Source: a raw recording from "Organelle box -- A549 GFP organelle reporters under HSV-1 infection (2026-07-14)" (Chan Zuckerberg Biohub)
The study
Live A549 human lung adenocarcinoma cells, each well carrying one GFP-tagged organelle marker, are left uninfected or given mCherry-tagged herpes simplex virus 1 (HSV-1) at MOI 3 and imaged every 3 h on a spinning-disk confocal.

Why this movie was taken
It is one of many fields in a survey of organelle reporters with and without virus; nobody chose it for what it shows. This field is from infected well D5; uninfected wells A5 and B5 carry the same marker. Top left: GFP-tagged PNPLA2, a marker for lipid droplets (maximum projection, which may not span the cells' whole depth). Top right: label-free phase, one plane. Bottom left: the virus's mCherry, which fills infected cells, one plane. Bottom right: Hoechst (DNA), one plane. Six frames, at 0, 3, 6, 9, 12 and 15 h after virus was added; 0.351 µm per pixel. Fluorescence is reduced in size, with fixed contrast and gamma 0.7; the brightest parts can saturate. Bleaching, drift and focus are not corrected. Cells can move, divide or detach unseen between frames.

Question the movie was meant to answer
Do the PNPLA2 signal, cell shape, nuclear DNA stain and viral mCherry change over 15 h after virus is added, and if so when and in which cells?

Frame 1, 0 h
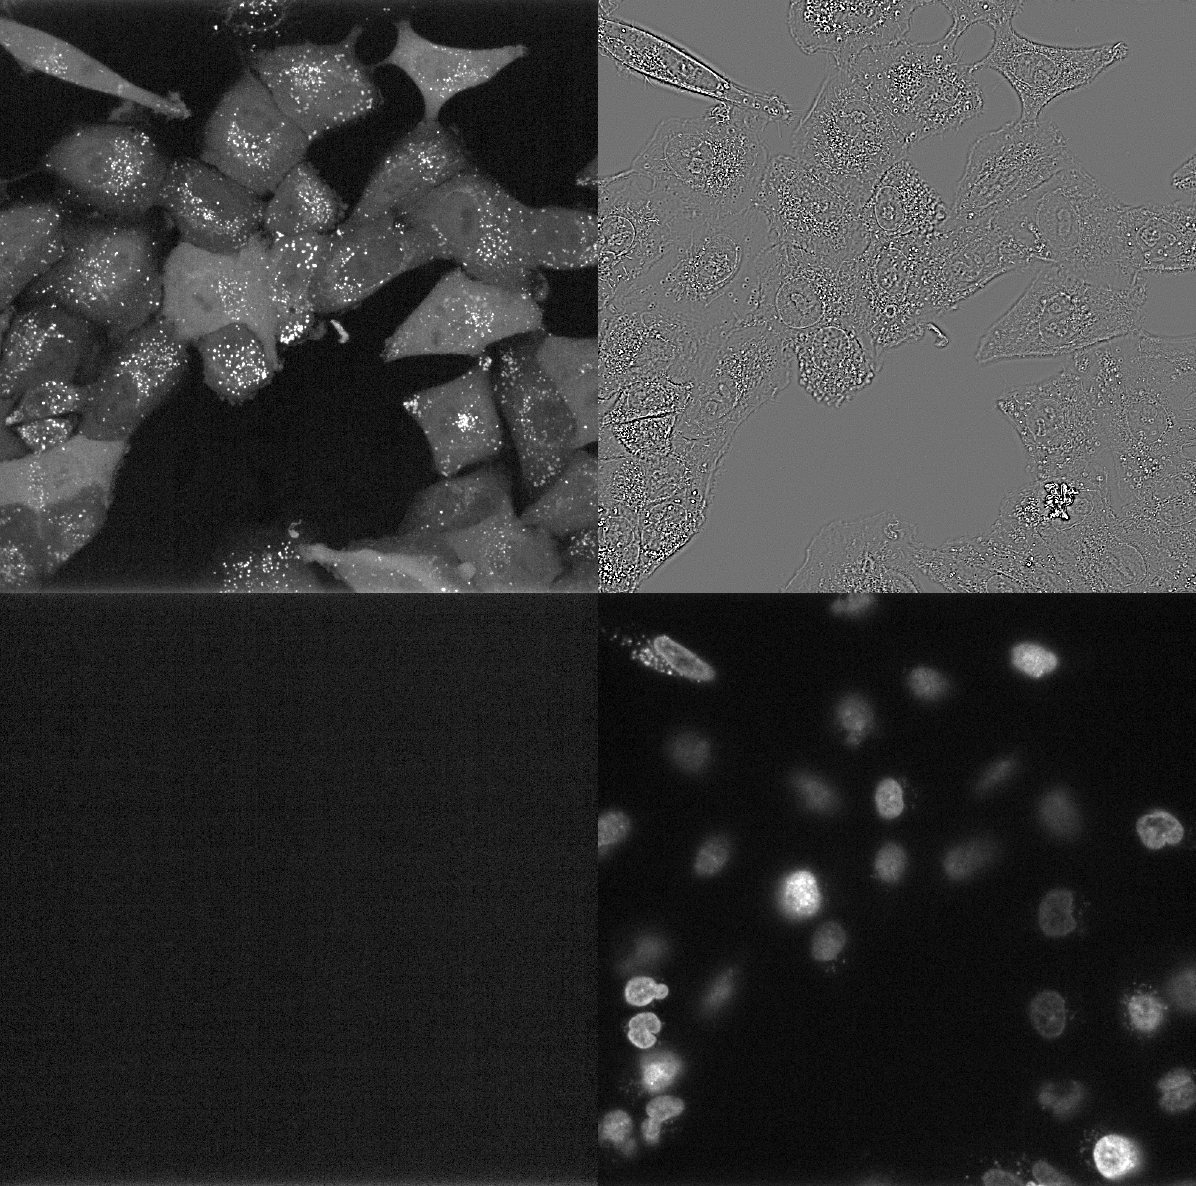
These A549 lung carcinoma cells store neutral lipid in droplets, and PNPLA2 (adipose triglyceride lipase, ATGL) is the enzyme that begins releasing it: it moves from cytosol to the droplet surface and cuts the first fatty acid from triglyceride, supplying mitochondria, membranes and signalling. The GFP tag therefore reports where the lipase sits, not how much lipid is stored or how fast it is broken down. HSV-1 is known to deliver its genome to the nucleus, express genes in a cascade, build replication compartments that push host chromatin aside, and round cells up. The experiment asks whether the lipase's distribution changes along that course.

At 0 h the cells look uninfected: mCherry is at background everywhere, as expected before viral genes have been expressed, though virus may already be binding. Most cells are flat and well spread, in an epithelial-like sheet with open gaps. PNPLA2 sits on many puncta, often clustered around the nucleus, above a diffuse cytosolic pool whose level varies widely between neighbours, probably reflecting uneven reporter expression. Nuclei are mostly oval and interphase, a few lobed; their differing Hoechst brightness partly reflects focus. One elongated cell already has Hoechst-positive specks outside its nucleus, so such specks alone cannot later be blamed on infection.

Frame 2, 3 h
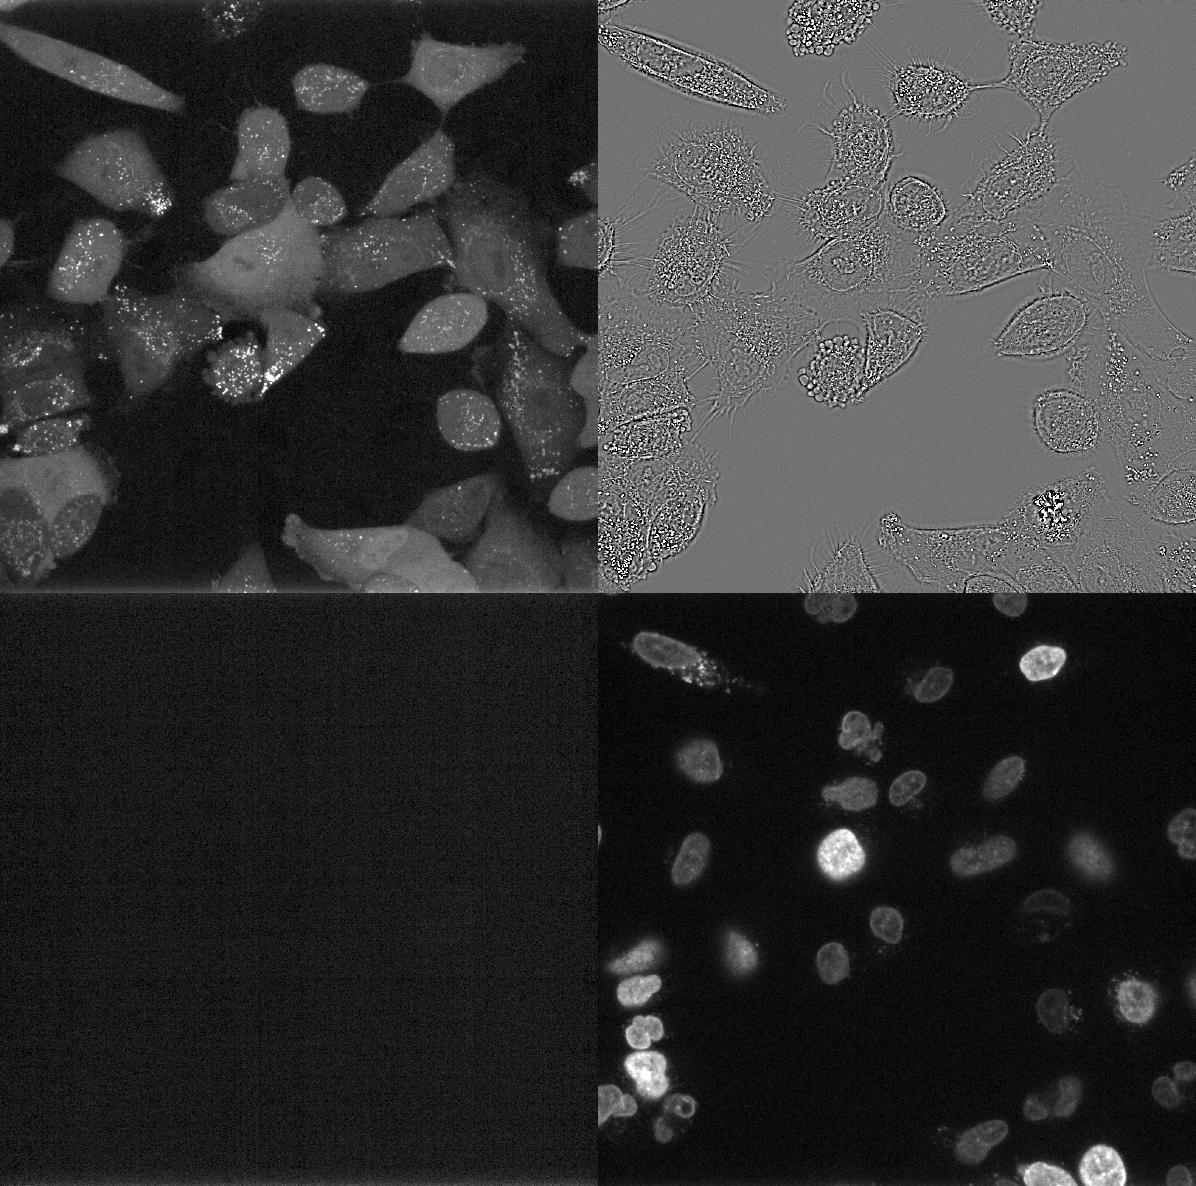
Many cells have pulled in their edges and lost spread area before almost any viral mCherry is detectable. Formerly flat, angular cells are now compact ovals trailing thin retraction fibres, which implies that adhesions were released while actomyosin tension drew the cell body in. The area covered by cells has fallen by nearly a quarter, whereas uninfected wells on the same schedule gained 12–19%, so routine imaging stress alone is an unlikely cause and an early response to virus is favoured. Two cells are covered in blebs, where membrane has probably come away from a stressed cortex, but one of them was already blebbing at 0 h. Several neighbours stay flat, so the response is uneven.

One contracted cell, a lens-shaped one whose nucleus is now a crescent, carries mCherry barely above background. Viral expression has probably begun there first, and its crescent nucleus may be an early sign of replication compartments.

PNPLA2 puncta are fewer and fainter against the cytosolic pool in many contracted cells. Puncta also dim in uninfected wells, and their density per cell area falls there by up to a quarter, much as here, so bleaching may account for a good part; thicker cells also raise the diffuse signal. Most other nuclei look sharper, partly from focus, with no clear viral chromatin pattern.

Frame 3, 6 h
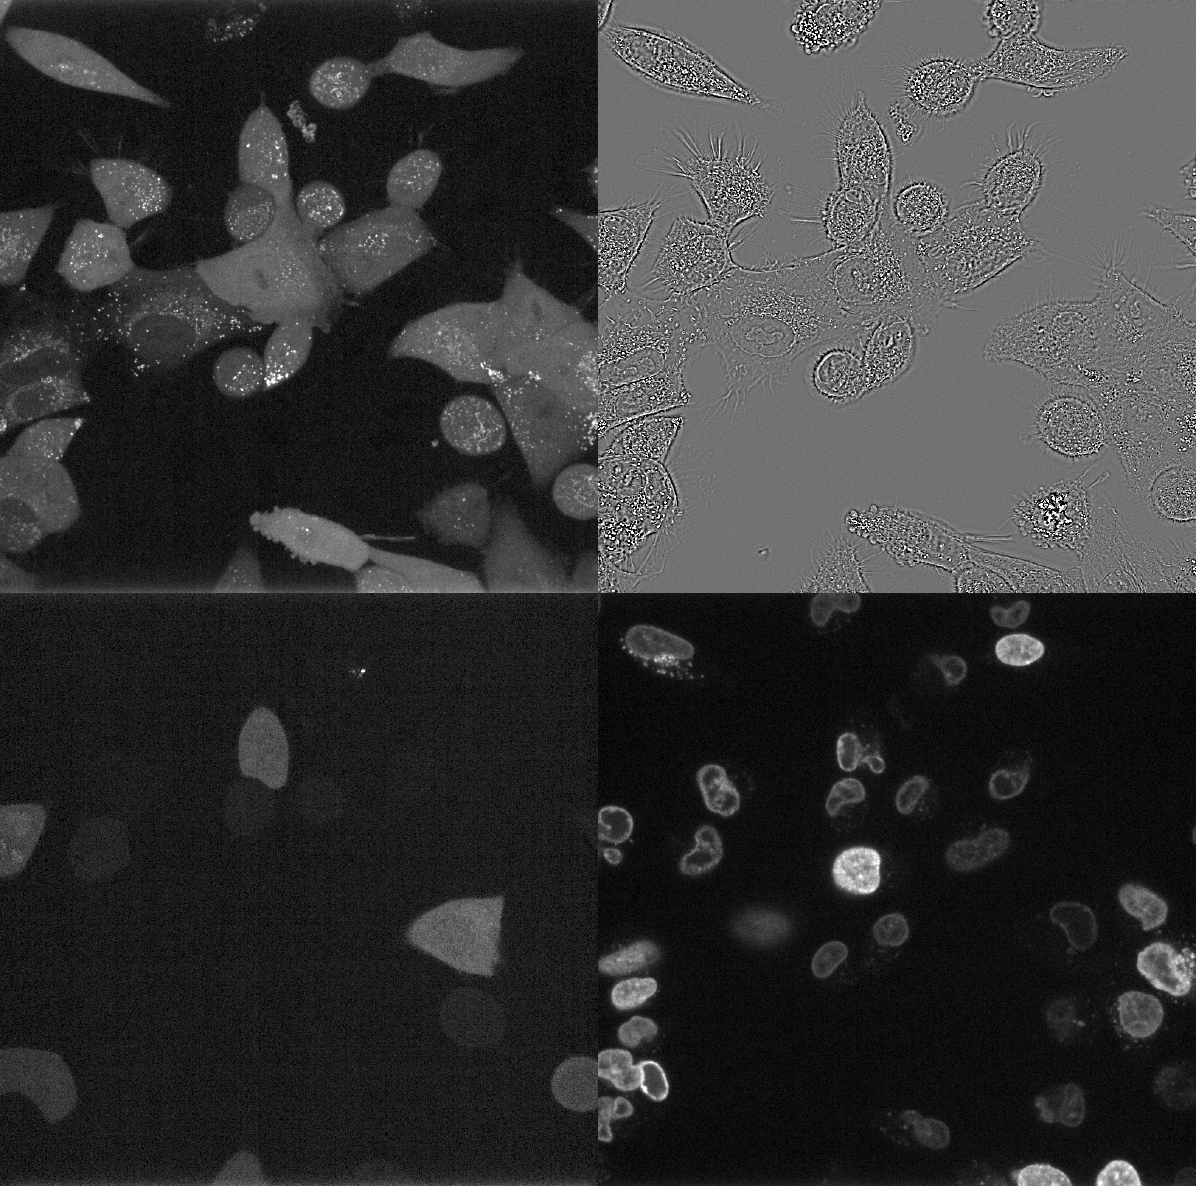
Viral gene expression has now produced clear mCherry in a subset of cells, fewer than half, at levels from strong to barely above background. Such staggering is expected at MOI 3, because genome dose and timing of entry vary between cells. The cells with the clearest signal mostly have hollow Hoechst nuclei, rimmed and often kidney-shaped, probably because replication compartments are growing and pressing host chromatin outward. A few compact cells with little or no mCherry show similar nuclei, so chromatin change may precede detectable reporter. The large flat central cell keeps textured chromatin and no mCherry.

Rounding does not track mCherry: some near-spherical cells are faint or negative, while a bright triangular cell is spread. By position it is the lens-shaped cell that was contracted, faintly mCherry-positive and crescent-nucleated at 3 h, so that crescent was probably an early viral sign and its contraction was partly reversible.

mCherry is already punctate in places: one rounded cell has a few bright foci over its rimmed nucleus with almost no diffuse signal, and a diffusely positive cell also holds foci.

PNPLA2 puncta persist in mCherry-positive cells, sparse in some, so lipase has not uniformly left droplets. In the rounded, weakly positive cell below the triangular one, PNPLA2 also lies along fine branching strands, so the lipase or its droplets can take a linear arrangement early in infection.

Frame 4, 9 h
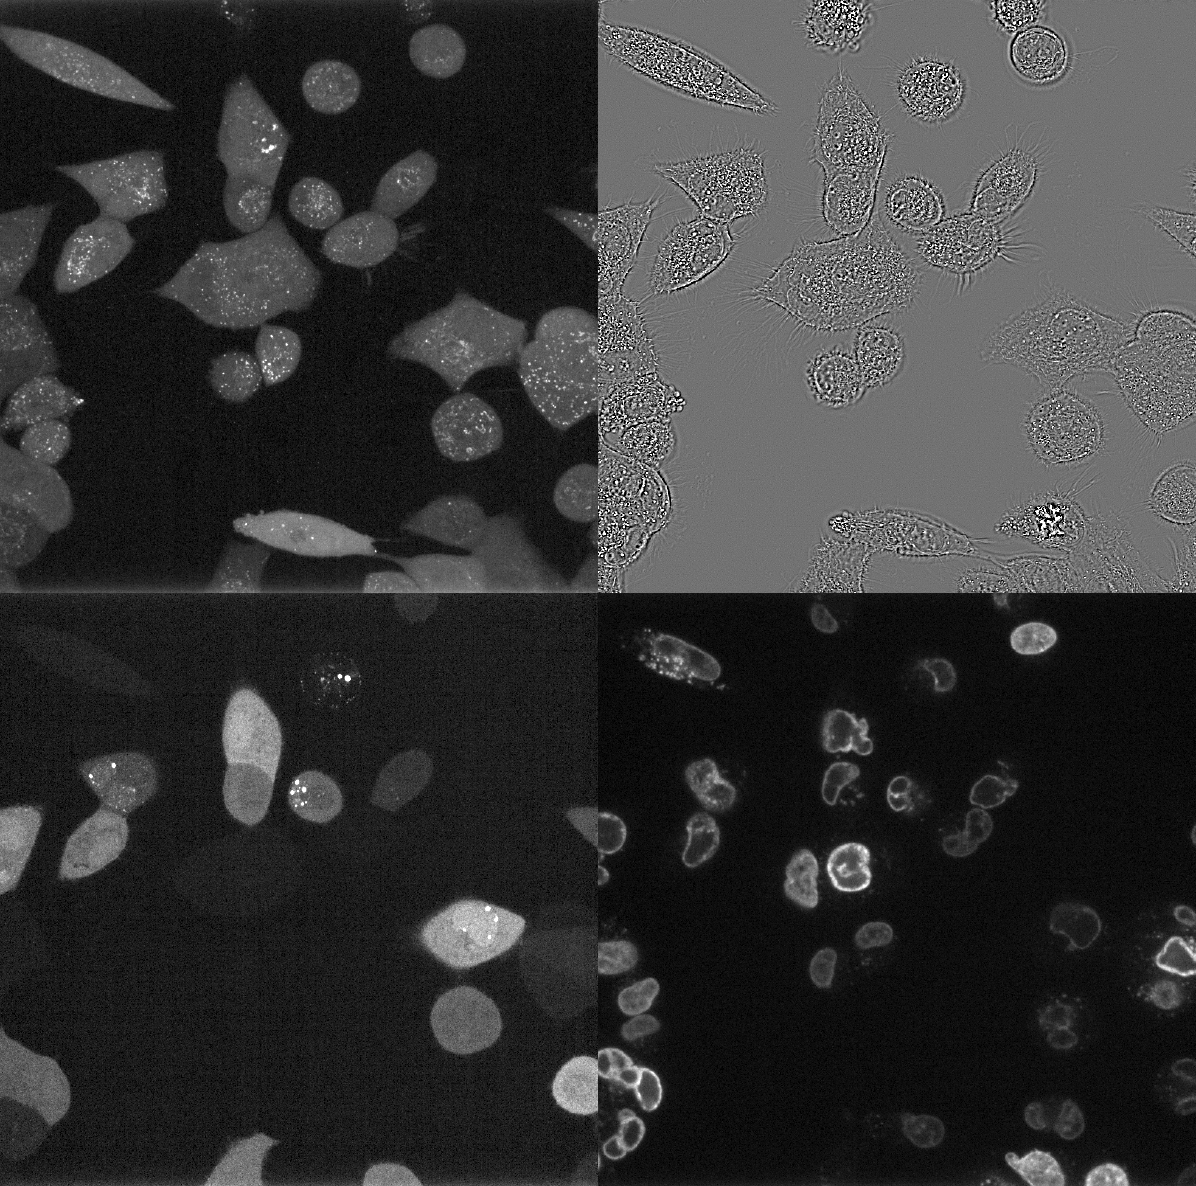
Infection now extends to most cells, with mCherry over roughly two-thirds of nuclei: it has brightened in cells already positive at 6 h and appeared, often faintly, in others. Foci have formed over the hollow nuclei of several infected cells, and in the brightest cell the product is already more concentrated over the nucleus than in the cytosol. The foci may be sites where a tagged viral protein concentrates for assembly, but the tag's fusion partner is not given, and some tagged capsid proteins aggregate in nuclei [PMC3432071]. In the rounded cell with almost no diffuse mCherry, large foci over the nucleus are now joined by a ring of small ones at the cell edge, so foci are not only nuclear.

The flat central cell has contracted, and its textured chromatin is now a bright rim with internal strands while its mCherry is barely above background. This supports chromatin remodelling before strong reporter signal. Its outline now holds a second, textured nucleus; the vanished flat neighbour had less than half its cytosolic PNPLA2, and the joined cell has an intermediate level throughout, with equal faint mCherry on both sides. Virus-driven fusion is plausible, though overlap is not excluded.

A spread, mCherry-negative cell with a compact bright nucleus has rounded into a smooth sphere, leaving thin fibres. The spindle cell with the most PNPLA2 also remains mCherry-negative. PNPLA2 puncta persist in brightly infected cells, so the lipase still has no uniform response.

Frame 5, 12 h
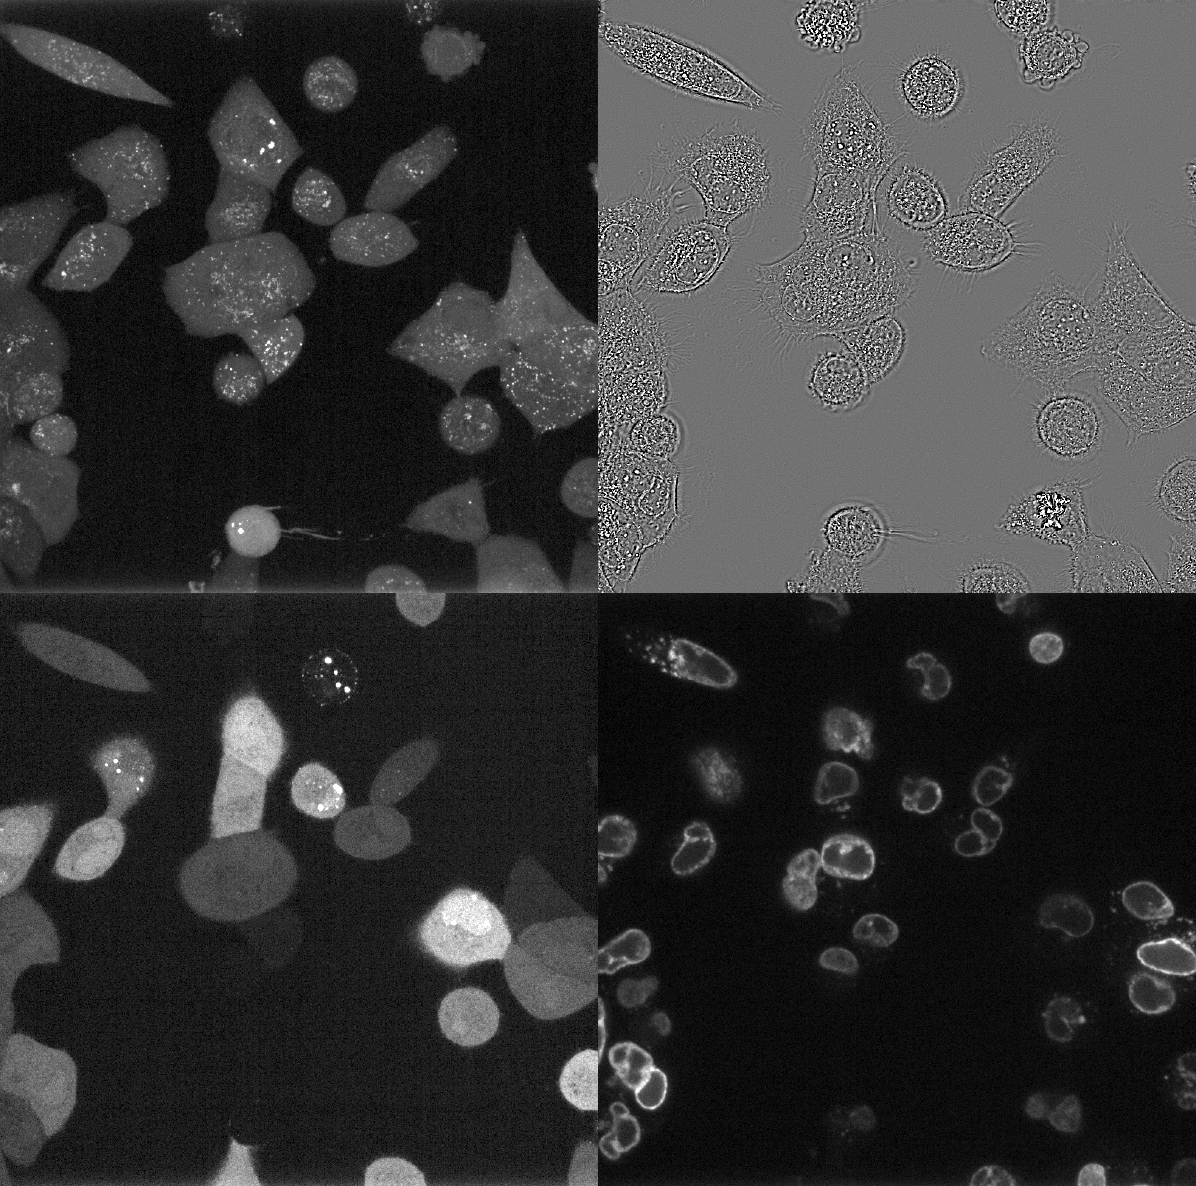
Infection has spread through most of the late-starting cells, while those already infected have accumulated more viral product. mCherry is now clear in the central cell, in the elongated cell with extranuclear DNA specks, and in a previously near-negative oval cell. The elongated cell's chromatin has also become a rim, consistent with expanding replication compartments. In the brightest cell the excess over the nucleus has grown from scattered foci into broad patches, so the product probably accumulates there. The rounded cell with little diffuse signal keeps its nuclear foci and its ring of foci at the edge, so this pattern is stable over hours.

One uniform mCherry field still spans both nuclei of the central cell as it brightens, strengthening the case for fusion; the second nucleus remains textured. HSV-1 infections rarely fuse cells unless the virus or conditions favour it [PMC5962101], so overlap still deserves a test.

Two mCherry-negative cells change shape: the former spindle rounds up, leaving retraction fibres, while the cell that had been a smooth sphere at 9 h now blebs as its nuclear profile shrinks by about a quarter. Cortical stress or early death is possible, and neither slow infection nor virus-independent damage is excluded.

PNPLA2 puncta persist and gather more closely around the central cell's nuclei, suggesting droplet repositioning rather than lipase loss.

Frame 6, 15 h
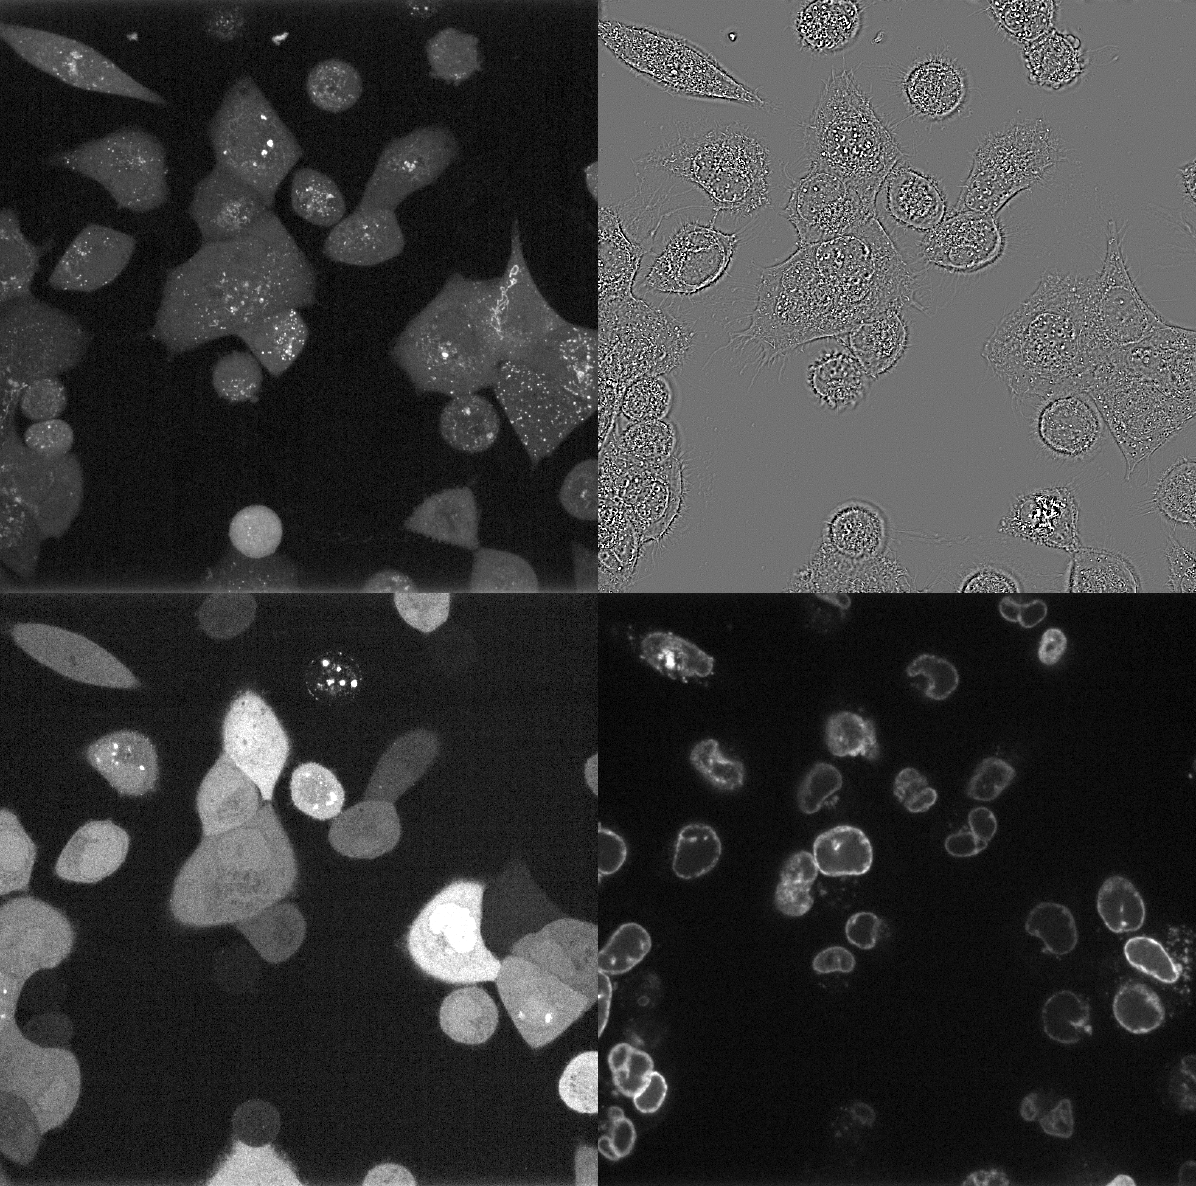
Viral expression is still recruiting late cells, and nearly every nucleus now lies in a cell with some mCherry. The former spindle, still rounded and with its retraction fibres almost gone, shows faint mCherry, so its long reporter-negative phase may have been slow infection rather than resistance. A cell at the field's edge that blebbed early has smoothed and become clearly positive, as has the small cell under the central one. In the brightest cell, product over the nucleus has grown into a large mass, and a neighbour has gained foci, consistent with late accumulation, though aggregation remains possible.

The cell whose nucleus shrank is still blebbing, its nucleus still small, and it now has mCherry just above background. It has therefore probably been infected too, and its blebbing persists over hours without visible break-up; whether it is dying remains open. Several infected cells, including the central one, look flatter and more angular, so contraction is partly reversible. The central cell's second nucleus stays textured within one mCherry field.

PNPLA2 now forms a beaded, branching network in a weakly mCherry-positive triangular cell, perhaps aligned droplets or lipase on membranes; finer strands were seen at 6 h in a nearby rounded cell. Its neighbour keeps dispersed puncta. The diffuse PNPLA2 signal has dimmed in many cells, but uninfected cells dim by about a quarter to a third over the same 15 h, so bleaching may suffice and viral host shutoff need not be invoked.

